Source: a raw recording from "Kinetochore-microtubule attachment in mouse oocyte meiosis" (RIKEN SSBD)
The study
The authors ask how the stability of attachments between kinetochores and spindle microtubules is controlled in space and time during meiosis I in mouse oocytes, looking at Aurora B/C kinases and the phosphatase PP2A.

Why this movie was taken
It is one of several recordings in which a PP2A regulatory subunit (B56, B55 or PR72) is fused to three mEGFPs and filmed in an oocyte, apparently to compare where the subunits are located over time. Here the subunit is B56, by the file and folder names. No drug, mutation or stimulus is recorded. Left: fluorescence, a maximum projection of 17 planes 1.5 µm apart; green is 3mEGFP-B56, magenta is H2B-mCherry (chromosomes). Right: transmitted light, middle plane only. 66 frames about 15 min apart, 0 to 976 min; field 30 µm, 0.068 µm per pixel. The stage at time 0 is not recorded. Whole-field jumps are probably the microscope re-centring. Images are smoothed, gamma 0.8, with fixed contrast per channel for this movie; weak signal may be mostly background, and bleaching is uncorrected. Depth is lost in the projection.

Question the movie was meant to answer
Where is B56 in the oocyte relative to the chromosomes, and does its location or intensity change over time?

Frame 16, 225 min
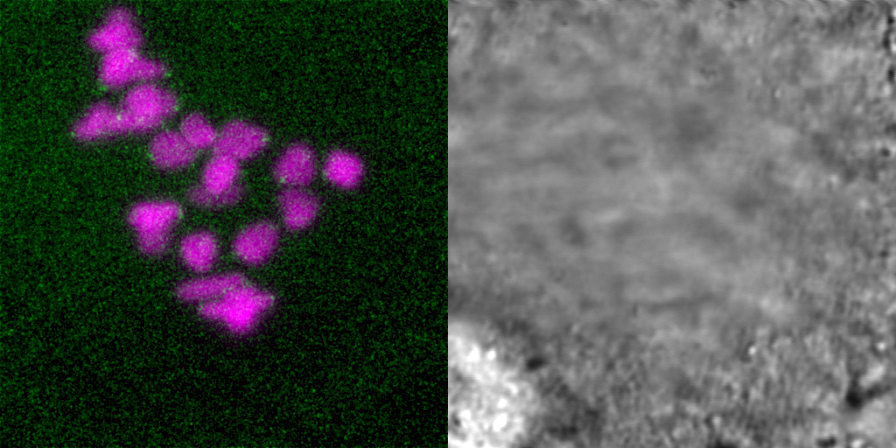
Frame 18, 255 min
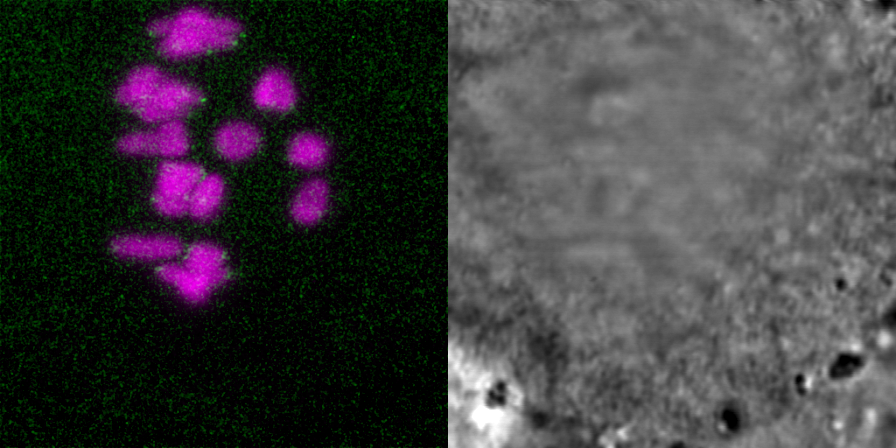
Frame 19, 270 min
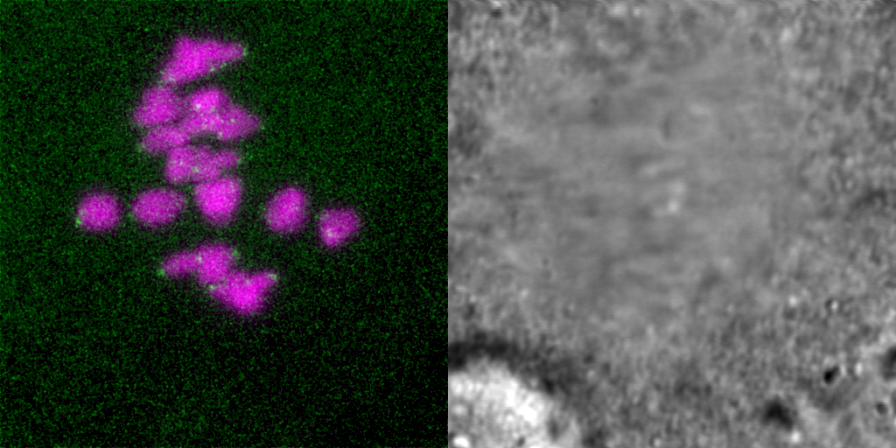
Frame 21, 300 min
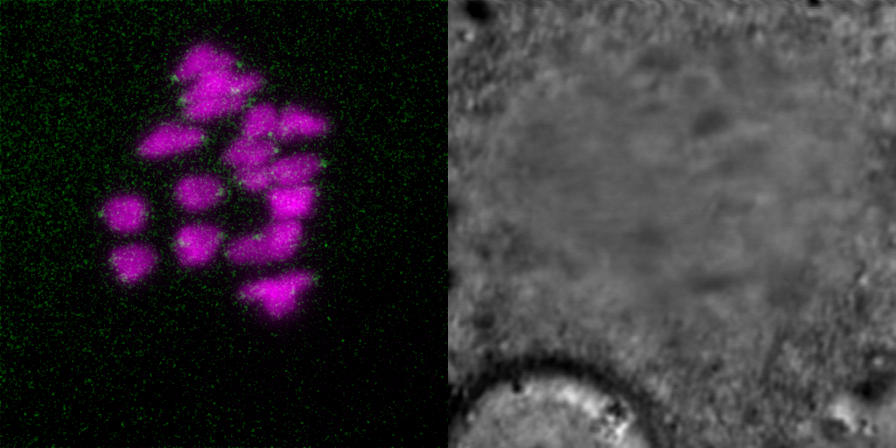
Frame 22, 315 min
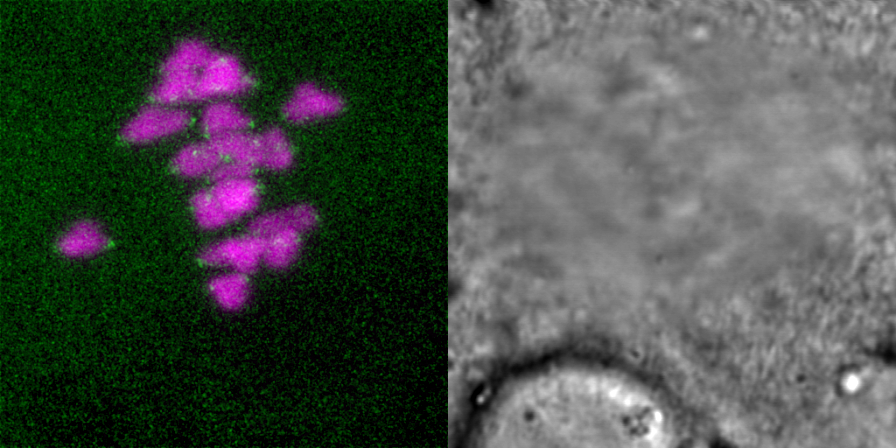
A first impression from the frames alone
Off-plate bivalents sweep across the spindle as a group, which may be one belt arc swinging rather than separate attachment errors. Seen: at 240 and 255 min four bivalents lie together on one flank. At 270 min two lie on each flank, in a row roughly along the spindle axis. At 300 min a similar group of about five lies on the opposite flank, and by 315 min only one remains. My notes read this as individual attachments being made and released. The ordered passage from one side to the other in about 45 min also fits a tilted ring-like belt, or a turning spindle, whose near or far arc moves coherently in projection. Established: mouse prometaphase I bivalents can form a ring-like belt. Inference: much of the apparent error correction here could be collective motion. The two readings give opposite answers about how unstable the attachments are while B56 accumulates.

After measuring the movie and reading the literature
Stray chromosome pairs switch spindle sides in egg
In one maturing mouse egg a few unstretched chromosome pairs lie first mainly on one side of the chromosome plate, then on both sides at once, then mainly on the other, which fits several pairs shifting separately, perhaps on a turning spindle, better than one thin ring swinging over, but depth was lost so this is not proven.

The test that would decide this, tracking every bivalent in 3D, cannot be run on a projection taken every 15 min. What follows concerns one event in one oocyte.

During late prometaphase I, mouse bivalents gather in a belt round the spindle and are then stretched between the poles while attachments are still unstable (background). The frames, 225-315 min with nuclear envelope breakdown near 15-30 min, fall roughly in that period.

The change of side is seen. Skewness of chromosome signal along the likely spindle axis goes from +0.76 at 255 min through +0.07 to -0.71 at 285 min, with the same signs at both ends for three assumed axes. How much signal lies off the column depends on where the column is drawn. It is not one group passing over: bivalents lie off both sides at 270, 285 and 315 min, including a frame the first reader was not shown. The displacement appears to run toward the poles, not onto flanks.

A thin tilted belt must pass through edge-on to exchange its arcs. In 2 of 2 intermediate frames the spread stays at 3.5-3.9 µm; simulated edge-on belts up to 2 µm thick never reached that in 600 runs, and edge-on-like plates in a sister movie measure 2.4-2.7 µm. A single thin planar swing is therefore unlikely.

Several measurements go the other way. The wide spread rests on about four bivalents per frame, and its bootstrap interval at 270 min is 1.9-4.0 µm. A 2.6 µm belt at 20 degrees reaches the observed spread in 17% of runs. Between 285 and 300 min four bivalents can be matched by hand as if tilting together. The vacuole moves past the chromosomes. Two registration tests had no power, and the automatic shape test showed no elongation contrast. Projection can hide depth, and focus seems to change at 255 and 300 min; neither would by itself carry bivalents across the plate, but overlap makes identities insecure.

In other movies, 0 of 5 shows a clear passage; 4 of 5 show round bivalents off the plate, in L17 beyond both faces at once. One movie is face-on and untestable.

The best reading, about 60%, is ordinary: several unstretched bivalents shifting separately, with some turning of the array. Release of attachments is untested. The source paper was not readable beyond its abstract. The nearest opened papers describe the belt (PMC12457643) and spindle turning that needs registration in meiosis II (PMC11423871). What remains is this one sequence, and a reason to count misaligned bivalents in the spindle's own 3D frame.

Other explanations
1. Mixed motion: real turning of the array is the major part, with individual moves added. About 25%. For: hand-matched coherence at 285-300 min; vacuole slides relative to the chromosomes (by eye); green level changes. Against: simultaneous outliers on both sides. Not excluded.
2. One thin planar belt or disc swinging through edge-on (the titled reading). About 7%. For: a ring at 35 degrees gives SD 3.4-3.6 µm, as at 255 and 300 min. Against: it must cross edge-on, and neither intermediate frame is narrow; a crossing between frames would not leave two outliers on each side at 270 min. Depends on assumed radius and thickness.
3. Thick, non-planar or deforming belt moving together. About 6%. The thin-belt test does not exclude it; both matching tests had no power.
4. Imaging artefact as the whole cause. About 2%. Re-centring shifts all objects together; a depth change or truncated stack could hide bivalents but not carry them to the other side.

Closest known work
Nearest opened: PMC12457643 (Kif11 mouse oocytes, passages). Same: the prometaphase belt (citing Kitajima 2011) and bivalents that stretch at different times by position (citing Takenouchi 2024). Differs: no group swing in the passages read.
PMC11423871 (opened, passages): meiosis II mouse spindles often translated or rotated by microns or degrees, and movies were registered to the spindle frame. Same caution; different stage.
PMC3816256 (Sgol2, opened, passages): phases of congression and biorientation with live H2B imaging. No swing in passages read.
PMC7363986 (opened, passages): summarises Yoshida 2015, stretching near 3-4 h after nuclear envelope breakdown, unstable attachments.
PMC2615114 (not opened, abstract): moving achiasmate chromosomes in Drosophila prometaphase I.
Kitajima 2011 (not available, citation only): complete kinetochore tracking in mouse oocytes, by title the direct 3D precedent.
Left as new: only this one sequence, bivalents outlying on one side, both, then the other within about 45 min, with no established mechanism.

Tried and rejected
1. 2D rigid registration with optimal matching: main movie medians 0.95-1.30 µm for transitions from 255 to 315 min; unrelated frames 0.80-1.18 µm. No power.
2. One-coordinate matching allowing any rotation about the plate's vertical: consecutive 0.11-0.18, unrelated 0.06-0.24 µm. No power; a general rigid 3D turn is neither supported nor excluded.
3. Automatic shape contrast: failed, 3 near-column objects, median 0.91 against 1.14 for outliers, the opposite of an elongated column.
4. B56 dots as kinetochore markers: mostly noise on chromosome edges.
5. My first simulation used a 1.3 µm belt; repeating with 2.0 and 2.6 µm and rotation-free measures weakened the case against a thick belt.
6. An earlier hand argument that two outliers must diverge by about 10 µm depends on assumed matches and is no longer used.

